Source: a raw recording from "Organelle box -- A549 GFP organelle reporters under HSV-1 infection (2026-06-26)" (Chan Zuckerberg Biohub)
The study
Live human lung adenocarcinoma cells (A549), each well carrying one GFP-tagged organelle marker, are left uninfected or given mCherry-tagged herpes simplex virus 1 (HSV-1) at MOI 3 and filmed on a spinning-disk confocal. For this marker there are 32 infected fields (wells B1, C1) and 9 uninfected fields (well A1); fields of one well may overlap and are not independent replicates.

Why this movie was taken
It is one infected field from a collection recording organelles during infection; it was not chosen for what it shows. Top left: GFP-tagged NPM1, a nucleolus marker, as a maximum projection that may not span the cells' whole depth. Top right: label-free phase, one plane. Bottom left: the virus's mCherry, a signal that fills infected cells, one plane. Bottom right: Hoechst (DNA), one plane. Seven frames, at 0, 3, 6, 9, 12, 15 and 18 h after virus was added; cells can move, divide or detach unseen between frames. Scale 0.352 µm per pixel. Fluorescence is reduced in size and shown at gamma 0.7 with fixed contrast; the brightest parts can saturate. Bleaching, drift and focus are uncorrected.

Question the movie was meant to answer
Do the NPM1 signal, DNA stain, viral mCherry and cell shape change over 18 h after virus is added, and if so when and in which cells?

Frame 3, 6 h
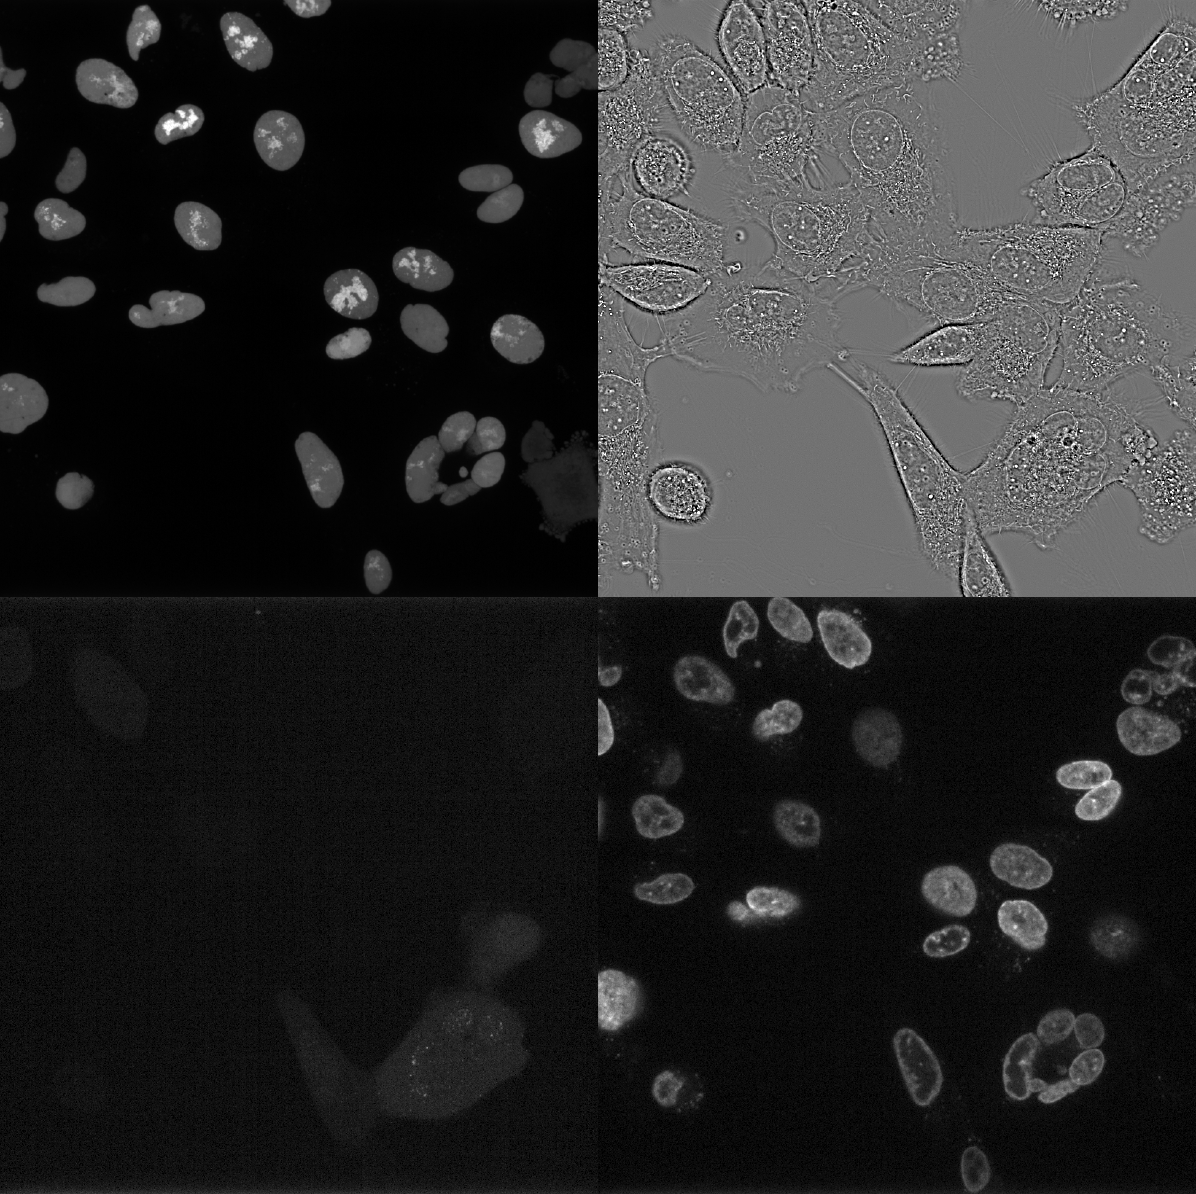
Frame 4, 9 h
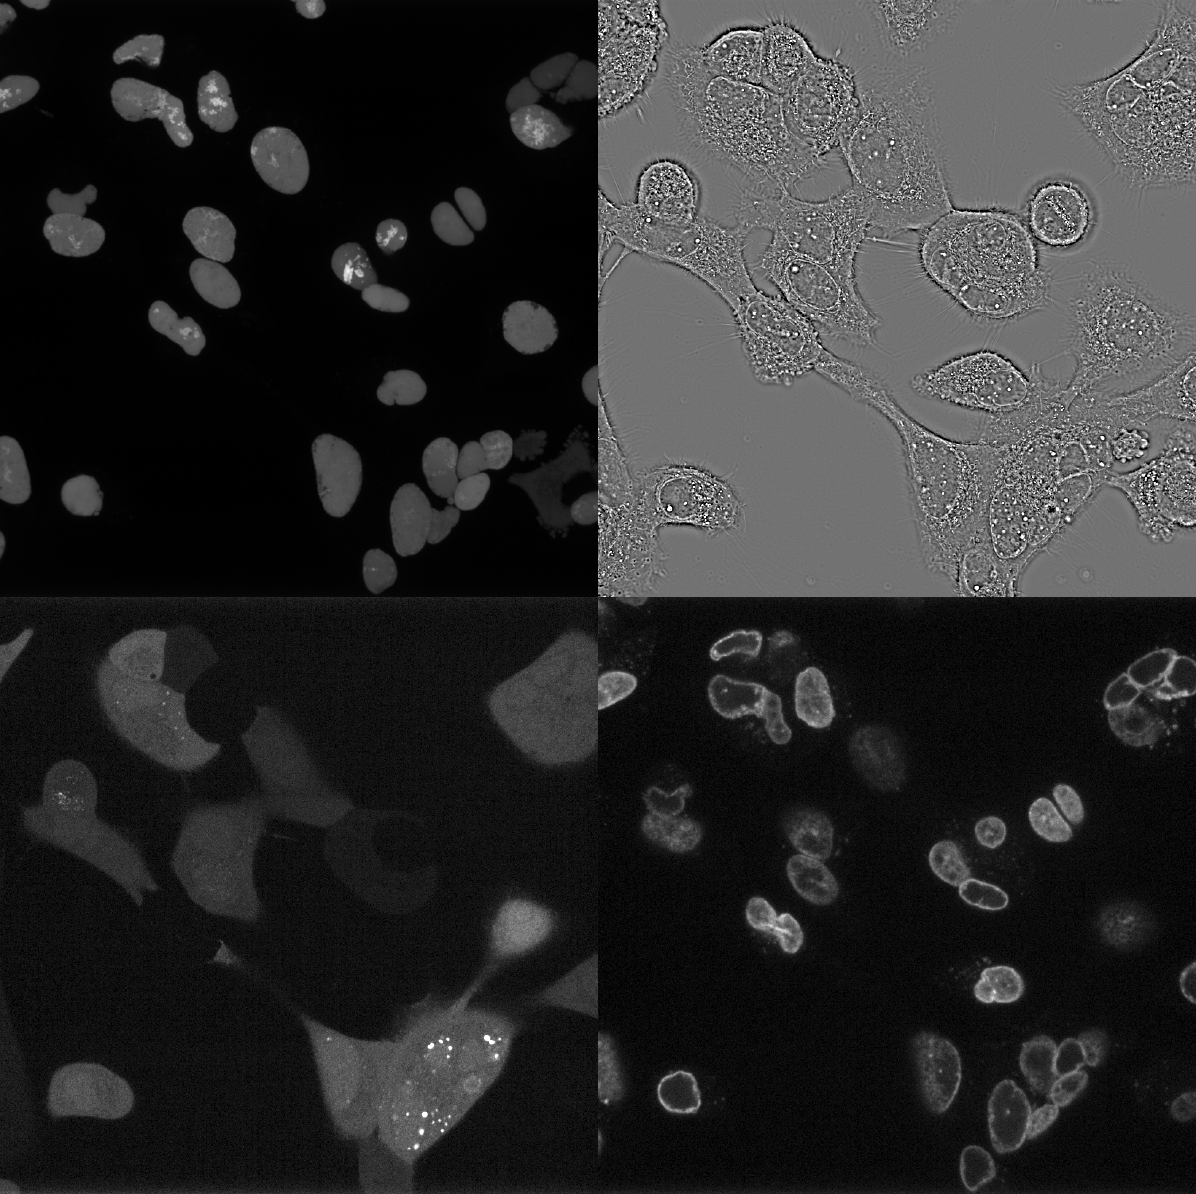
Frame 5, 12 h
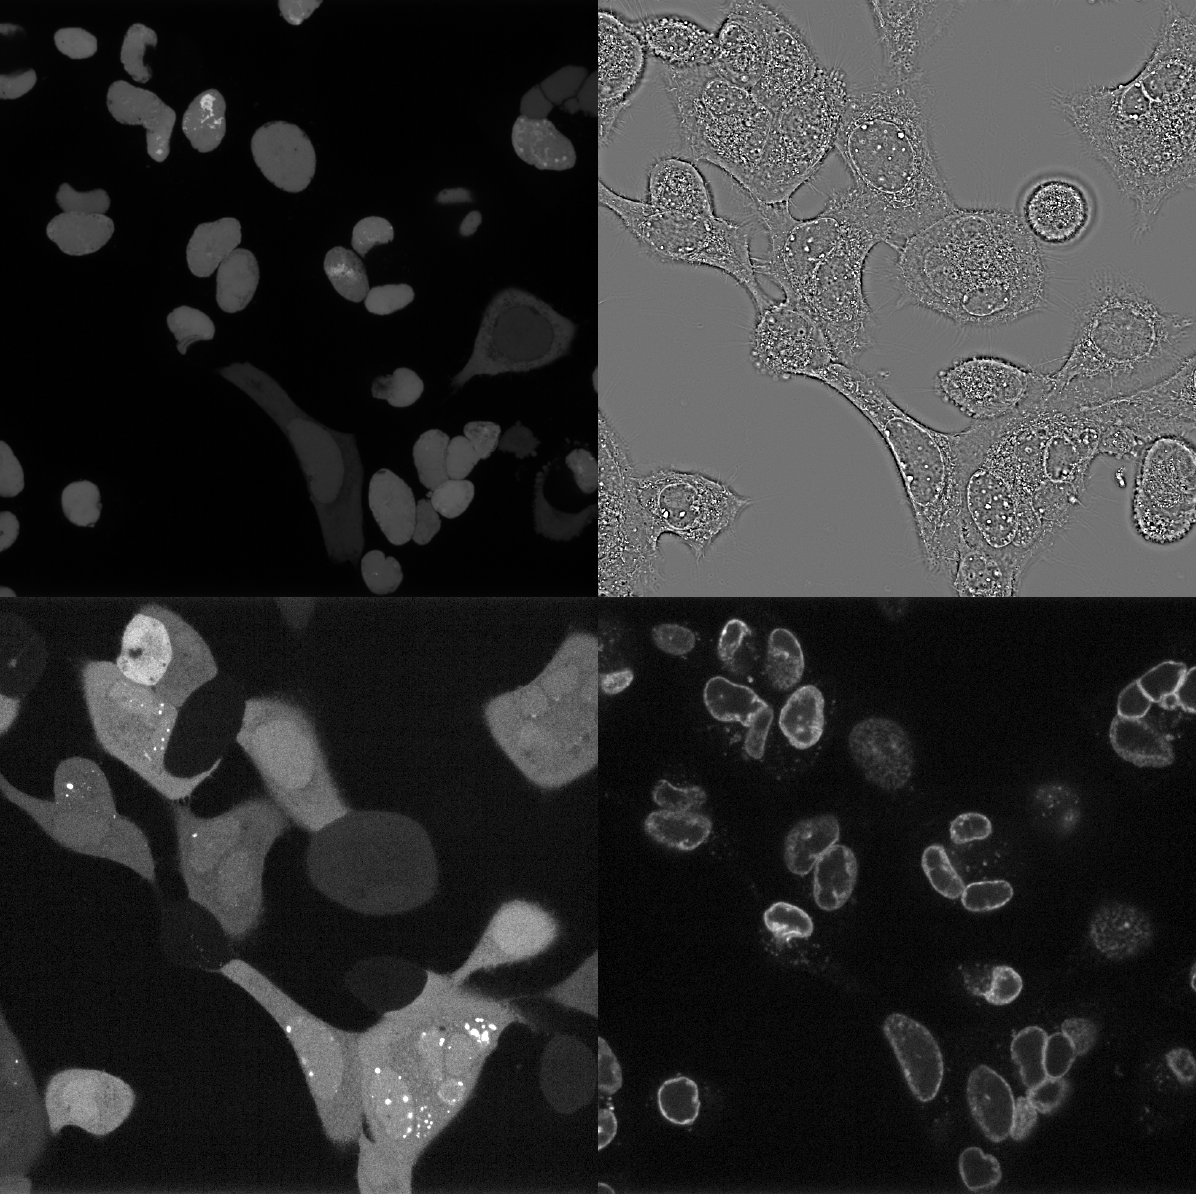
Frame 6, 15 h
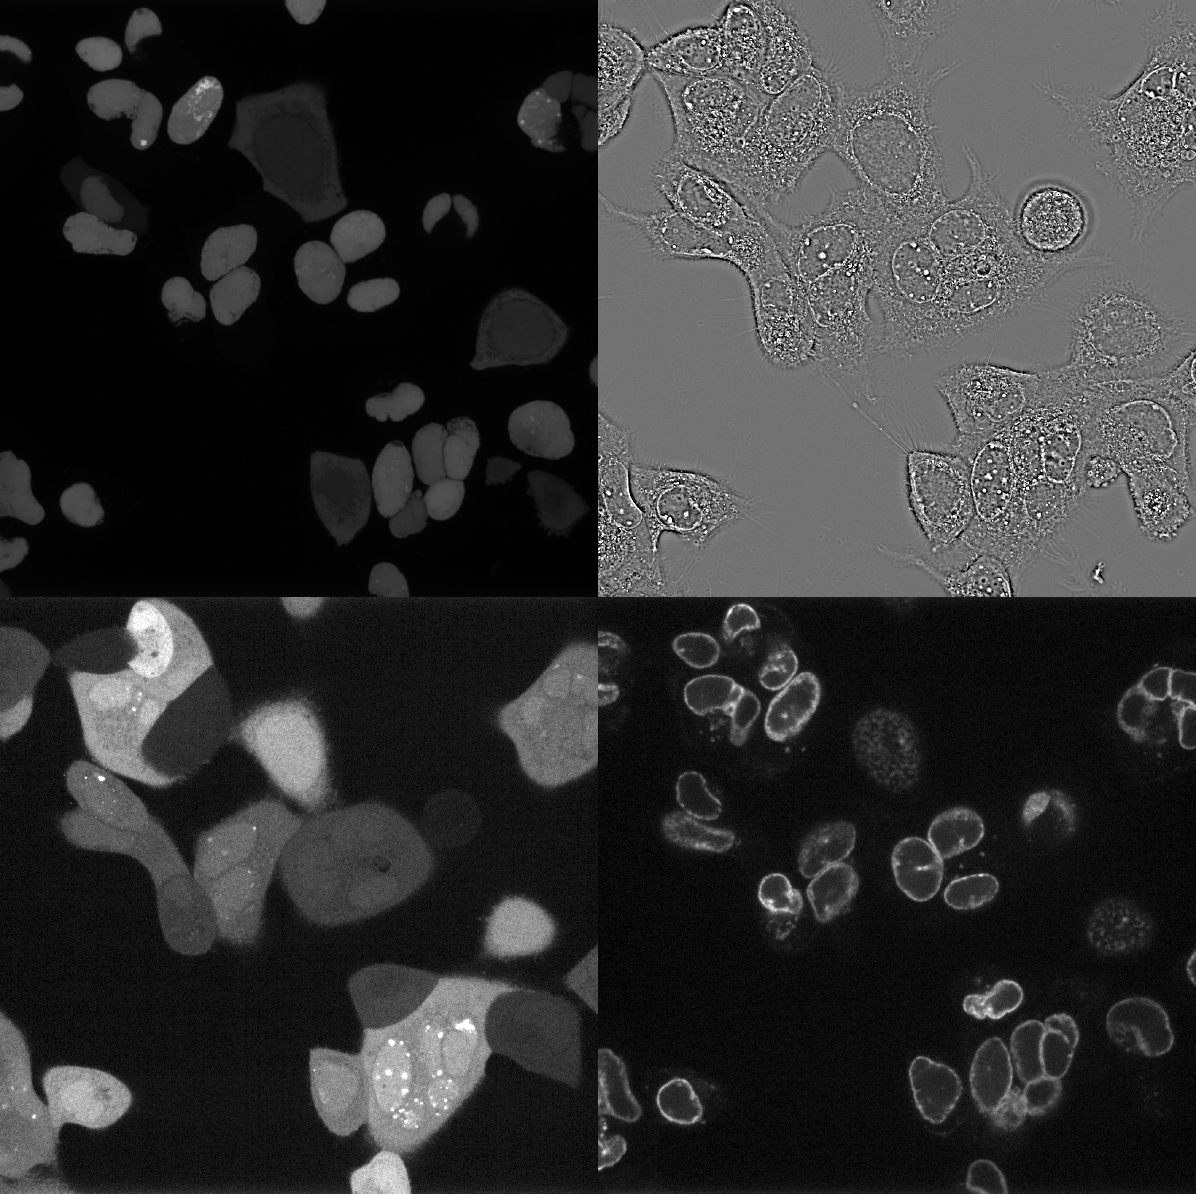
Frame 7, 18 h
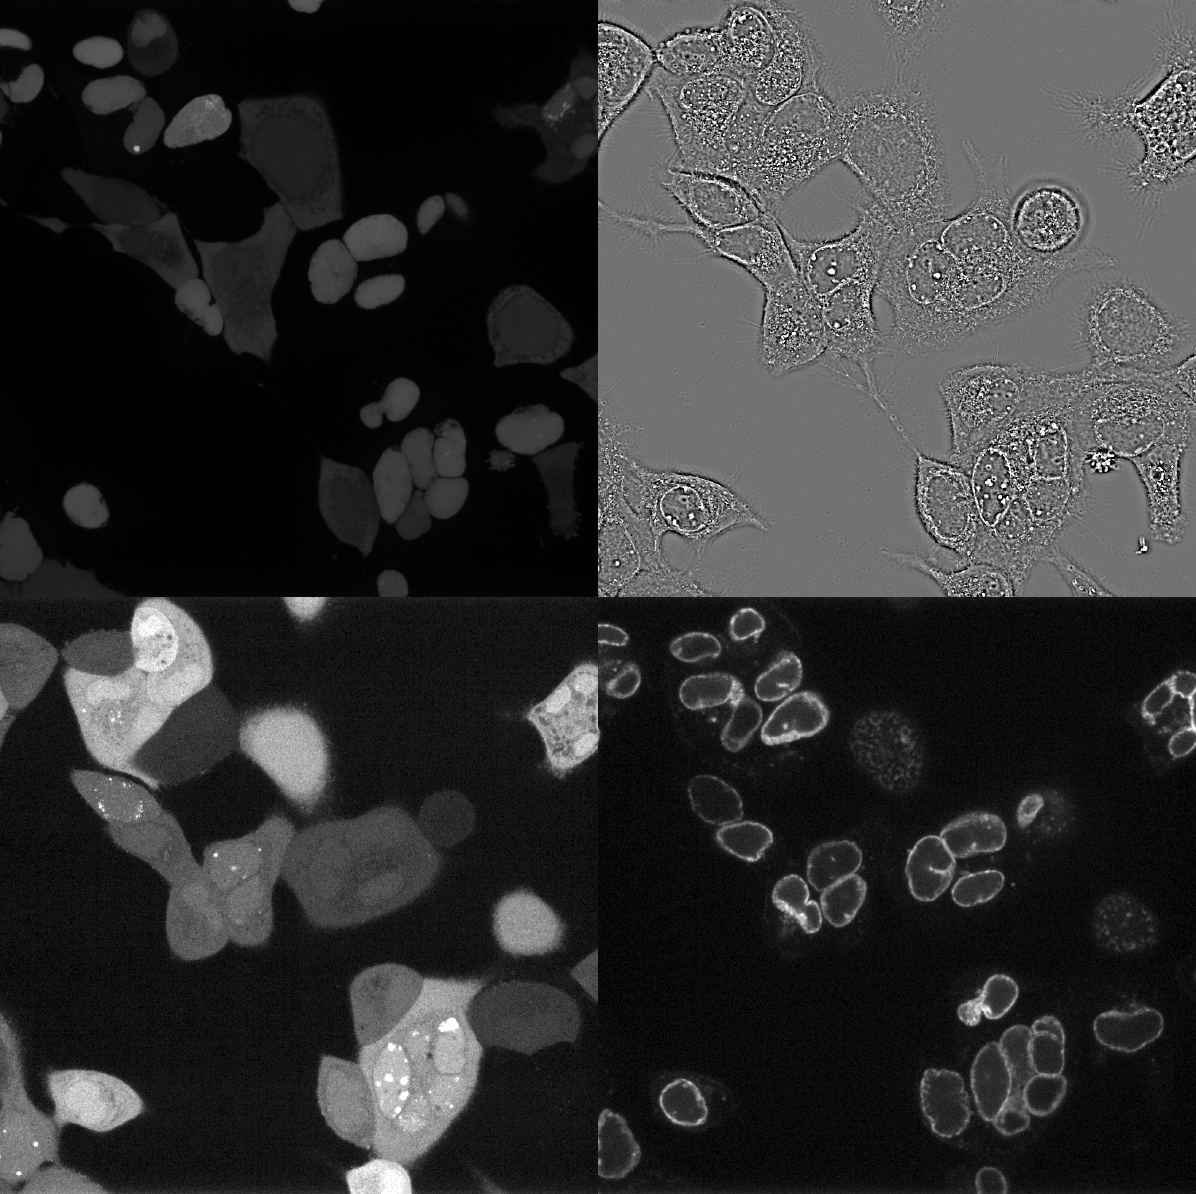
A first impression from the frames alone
Cytoplasmic release of NPM1 is a separate step from nucleolar dispersal, and the bottom multinucleate cell escapes it despite early, strong mCherry. Seen: NPM1 fills the cytoplasm of the tailed and elongated cells at 12 h, the upper-central cell by 15 h and several more by 18 h, mostly with a Hoechst outline still present. At 6 h the elongated cell, the multinucleate cell and the cell above them were the first mCherry-positive group. The multinucleate cell keeps NPM1 in its nuclei to 18 h, so neither onset nor level of reporter expression sets release. Inference: retention has its own trigger, such as pore or envelope permeability or active import. Many nuclei sharing one cytoplasm may buffer it. Cytoplasmic NPM1 alone is not infection-specific.

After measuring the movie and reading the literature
Nucleolar protein spills into cytoplasm late in infection
In at least 14 herpes-infected cells across four filmed fields, the nucleolar protein NPM1 spread through the nucleus first and hours later also filled the cytoplasm; one early-infected cell with many nuclei kept it in, but a four-field check shows that having several nuclei does not reliably prevent this.

The mechanism is untested: no import reporter, lamin marker or death dye was filmed. What is seen is that NPM1 leaves the nucleus late in some HSV-1-infected A549 cells, after its nucleoli have dispersed.

In the main movie nucleolar contrast had largely gone by 9 h, yet apart from one almost GFP-free object every segmented nucleus kept a cytoplasm-to-nucleus ratio of 0.03 or less. The tailed cell reached 1.31 and the elongated cell 0.45 at 12 h; the upper-central cell reached 1.20 at 15 h. Integrated GFP changed 0.89x, 0.92x and 1.25x, so the protein mainly moved.

Across four infected fields I kept 12 clean events of 16 automatic detections. In 11 of 12 the nucleus was already smooth one frame earlier. Ten of 12 went from 0.02 or less to released in one 3 h step, but five passed through or were first caught at intermediate levels, so the change is fast rather than strictly all-or-none. In-plane mCherry fell in none. A Hoechst outline was visible in about 10, which argues against mitosis. Two multinucleate releases found by eye bring the total to 14.

The bottom multinucleate cell does retain NPM1, at 1.4-2.6 against nuclei of 106-161, despite early, rising mCherry; its cytoplasm rises slightly at 18 h. But many nuclei do not guarantee escape. The two-nucleus cell released here, and in B_1_0 a cell with three or four nuclei released fully between 15 and 18 h. Against my reading, a large syncytium in C_1_0 and a three-nucleus cell in C_1_9 leaked only partly, and 12 of 14 full releases were in single-nucleus cells. I have no count of all multinucleate cells, so slower release in them remains possible.

Reporter level is associated at 12 and 15 h but not 18 h, from few, non-independent nuclei. It is not sufficient: of 44 bright nuclei at 18 h, 7 were released and 20 clearly retained. 

Uninfected fields also contain cytoplasmic NPM1, in daughter pairs, mitotic cells and a cell without visible Hoechst, but show no late rise: 0/35 and 0/34 at 18 h.

Maximum projection can exaggerate thin cytoplasm and hides depth, and could account for the 1.25x gain; it cannot readily produce a ratio near 1 with a threefold nuclear fall. Single-plane mCherry and Hoechst limit the rankings and the outline claim. Three-hour sampling hides the true speed.

Nuclear barrier or import failure is the likeliest cause by inference. HSV-1 disperses B23 through UL24 and damages nuclear pores and envelope. The record reports no result. I call this a new case of a known kind; the 2011 B23 paper was not available and may describe more.

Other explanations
1. Mitosis or early G1: common in uninfected wells as daughter pairs with fragmented nucleoli, and a metaphase-like dark plate. Against, for the 12 events: smooth nuclei before release and Hoechst outline in about 10/12. About 7%.
2. Cytoplasts without visible DNA: an uninfected cell keeps cytoplasmic GFP for 9-18 h with no Hoechst at its centre (could be out of the Hoechst plane); a similar bystander sits at lower right of the main movie from 0 h. All 12 events have Hoechst. About 3%.
3. Dying cells: mCherry did not fall in 12/12, but some released cells round up or show a compact nucleus (one in B_1_0 at 15 h), and there is no death dye. About 15%.
4. Active export or import block instead of permeability: untested. About 15%.
5. Many nuclei buffer or slow release: the simple escape claim is contradicted by 2 full releases in multinucleate cells, but the C_1_0 syncytium and C_1_9 three-nucleus cell leak only partly (C about 8 and 5-15), and 12 of 14 full releases are single-nucleus cells. No denominator of multinucleate cells was obtained, so a partial effect is not excluded. About 20%.
6. Display or projection: <3% for the main effect.

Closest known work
Nearest: PMC3019417 (opened): HSV-1 redistributes B23/NPM1, UL24 sufficient. Same nucleolar step; cytoplasmic filling and per-cell timing are not described in this short abstract. Left as new: the later, cell-by-cell cytoplasmic step in live cells.
PMC6584977 (opened in passages): HSV-1 impairs nuclear pores and envelope, aided by Us3; electron microscopy of capsid release. Offers a mechanism; does not follow NPM1.
PMC10535440 (opened in passages): cites Lymberopoulos 2011 on UL24, B23 dispersal and nuclear egress, which I could not open; this could hold more.
PMC7948757 (opened in passages): HSV-1 stages vary strongly between cells at one time point, MOI 3; ICP0 moves to cytoplasm. Different protein.
PMC5676043 (opened in passages): 400 tagged host proteins tracked in HSV-1 infection; passages returned do not mention NPM1.
PMC4704560 (opened in passages): NPM1 shuttles and binds HSV-1 US11; biochemical.
PMC7575006 (abstract only): circovirus moves NPM1 to nucleoplasm and cytoplasm; different virus.

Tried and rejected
The ring/nucleus ratio works on the named cells but misses touching, split and edge cells and gives false hits near bright neighbours; 4 of 16 automatic events were removed by eye, not blind. It missed both multinucleate full releases, so it is biased against them. Some hand-placed cytoplasm boxes fell on nuclei or neighbouring cells and were ignored. Release rate per nuclei number was not computed because cell borders are ambiguous in one mCherry plane. mCherry p values treat nuclei of one cell and fields of one well as independent, which they are not.

